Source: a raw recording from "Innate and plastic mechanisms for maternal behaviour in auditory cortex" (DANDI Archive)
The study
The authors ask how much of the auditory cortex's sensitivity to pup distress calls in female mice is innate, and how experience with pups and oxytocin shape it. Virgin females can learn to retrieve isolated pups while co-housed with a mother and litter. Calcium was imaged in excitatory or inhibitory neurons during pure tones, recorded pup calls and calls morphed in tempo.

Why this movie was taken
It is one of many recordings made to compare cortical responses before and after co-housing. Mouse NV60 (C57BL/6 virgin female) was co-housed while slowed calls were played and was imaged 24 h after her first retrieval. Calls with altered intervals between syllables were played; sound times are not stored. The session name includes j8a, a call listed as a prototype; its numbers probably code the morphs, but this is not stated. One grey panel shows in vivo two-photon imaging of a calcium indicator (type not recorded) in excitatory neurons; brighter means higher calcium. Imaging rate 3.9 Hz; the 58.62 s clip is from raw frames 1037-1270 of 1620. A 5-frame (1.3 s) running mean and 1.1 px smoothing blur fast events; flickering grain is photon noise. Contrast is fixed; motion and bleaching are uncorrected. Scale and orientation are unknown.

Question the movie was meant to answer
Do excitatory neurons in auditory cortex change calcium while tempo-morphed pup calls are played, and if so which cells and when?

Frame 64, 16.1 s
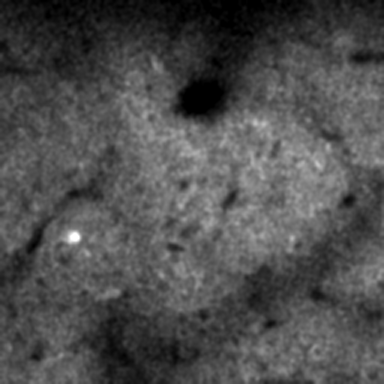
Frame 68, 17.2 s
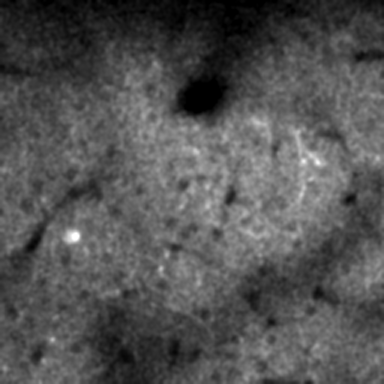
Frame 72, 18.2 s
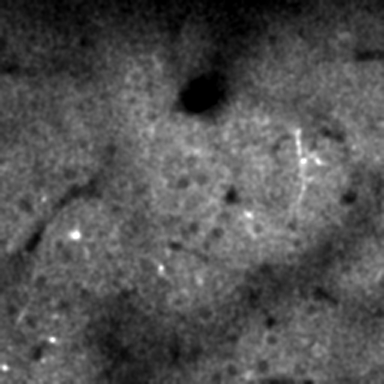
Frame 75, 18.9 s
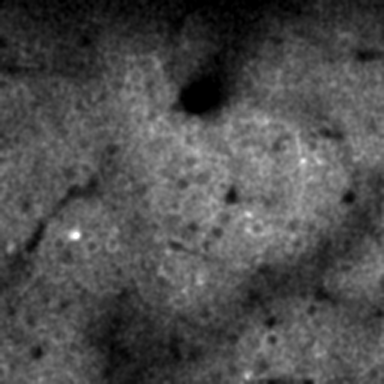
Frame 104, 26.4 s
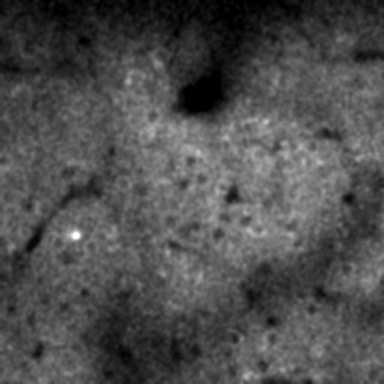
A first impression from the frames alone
Two exclusive activity patterns share one site: elongated structure plus distant spot, or branched dendrite without that spot. At 17-18.5 s a long beaded dendrite lights up with a branch point and a short side arm that lies about where the elongated body sits, but the edge spot does not visibly brighten. At 29, 46, 49 and 53 s the elongated body and edge spot brighten together and the long branch stays dark. This could be two neurons crossing, one linked to the broad event and one firing separately. It could also be one arbor with compartment-specific calcium, for example a dendritic event against somatic firing. The notes describe both patterns but do not contrast them. The section was shifting just before the 17 s event, so slightly different planes are a rival. However, the branch stays bright after the capillary has regained its shape.

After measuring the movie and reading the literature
Overlapping cortical branches light up separately
At one spot in a mouse's auditory cortex, two neighbouring branched structures lit up at different times in all eight clear events across two recordings, most likely because they belong to two overlapping neurons, although no three-dimensional image was available to prove it.

Not run, because the data are not available here: a z-stack or sparse fill, and traces over all 1620 raw frames. Neuron identity is therefore inferred.

What is seen: near the hooked capillary, a beaded branch with a node (A) and an elongated body plus a spot at the field's edge (B) brighten at different times. In the main movie A fires once (frames 67-78) and B five times. A's branch and node stay within the quiet range in 5 of 5 B events. Body and edge spot correlate at 0.90 and neither follows A.

A single A event proves little: a randomly timed one would miss B 66% of the time. The stronger test is a second recording in nearly the same plane, rec_15981156, which has one A and one B event. Templates from either recording sort the clear events of the other the same way, so one pattern dominates in 8 of 8 clear events. Leaving each B event out in turn gives the same answer. Two faint or mixed events in that recording were not counted. The baseline plane and another mouse gave no A match.

Several measurements go against a clean split. Edge spot and body core rise to 13-19% of their B level during A. The side arm is not separated from the node, and its proximal position was silent in the repeat A event. In that recording the lower-branch region rose in B as well, and the edge spot's rise was weak. 'Exclusive' is too strong, and 'share one site' is shown only as overlap in one optical section.

The best explanation is two overlapping neurons. Each pattern has its own hub and processes; A's node in the second recording is an active body with radiating processes. Further round cells light up separately at the same place, so the tissue is crowded and the side arm may even belong to a third cell. One arbor with independent compartments remains possible. In-plane motion peaked before A, and both patterns recur elsewhere, but motion can alter what appears here, as at frames 224-228, and axial motion was not measurable.

Frame averaging could hide short lags but not create events over 30 frames apart; smoothing and a single section could fuse the side arm with the body. What triggered the events is untested.

The source record does not mention this and the paper could not be opened. Transients from a crossing dendrite in a neuron's region are already illustrated in PMC8815790. What is left is one more example, at one site in one mouse: real, ordinary, and a caution for drawing a region on that body.

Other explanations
1. One arbor with compartment-specific calcium, about 12%. For: no dark gap between A's node and the side arm; weak B signal during A. Against: two hubs, each with its own processes; A's upper branch and node stay at baseline in 5 of 5 main B events and z at or below 0 in the B event of rec_15981156. High soma-dendrite coupling in traced layer 5 cells argues against it only if it applies here; the layer is unknown.

2. Plane shift revealing different structures, about 5% as the whole explanation. For: A follows the largest shift, and several B events coincide with 0.5-0.8 px shifts. At frames 224-228 a shift comes with body-like signal near (325, 168) without the edge spot, so motion can alter what is seen here. Against: A peaks after recovery; B at 207-212 has a stable position; both patterns recur in another recording. Axial motion could not be measured.

3. A third cell or mixture explains the side arm. Included in the best explanation as an open point; it does not alter the A/B split.

4. Noise or display artefact, about 1%: signals are many sd above quiet windows.

5. Chance timing: cannot be excluded as the reason A and B do not coincide. No mutual inhibition is claimed.

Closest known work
Nearest, opened: PMC8815790 (TUnCaT). Same: transients from a crossing dendrite or neighbour appear in a neuron's region and are recognised by a spatial profile that does not match the cell (Figure 1 caption). Differs: general method, other datasets. Left as new: only this one site in this mouse.

PMC6974354, opened: soma, trunk and tuft calcium in V1 layer 5. Same: asks whether events are compartment-specific; excludes overlapping dendrites and warns about movement. Differs: traced single neurons, high coupling.

PMC6664352, opened: review warning that apparent branch-specific events may be misread; cites about 15% of distal-tuft signals as independent of the trunk. Differs: no such site.

PMC9233502, abstract only: dendritic imaging in mouse auditory cortex after fear conditioning; different question.

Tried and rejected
- Registration, to see whether the 1.6 px in-plane shift explains A: A outlasts it.
- Faster decay of the side arm than the upper branch as a sign of separate origin: the lower branch also decays fast; not usable.
- Scaled-B subtraction from A: over-predicts the edge spot (192 vs 101) and is limited by saturation.
- Using main-movie templates on the main movie alone: partly circular, so replaced by cross-recording and leave-one-out fits.
- B-template hit at frames 190-194 in rec_15981156: centroid (327.6, 159.2), not (317.9, 162.0); a neighbouring bright cell.
- Frames 125-130 (weak B, 0.18) and 174-179 (mixed, 0.14 and 0.13) in rec_15981156: not counted.
- Baseline movie, B match 0.45 at frame 94: different plane with two large active bodies nearby; not counted.
- Could the processing create it? A 5-frame mean blurs 1.3 s and can hide short lags or brief co-activation, but A and the nearest B event are over 30 frames apart, so it cannot create the split. The 1.1 px smoothing can fuse the side arm with the body. A single optical section superimposes structures at different depths within it, which probably makes them seem to share a site. The excerpt (234 of 1620 frames) may miss joint events.

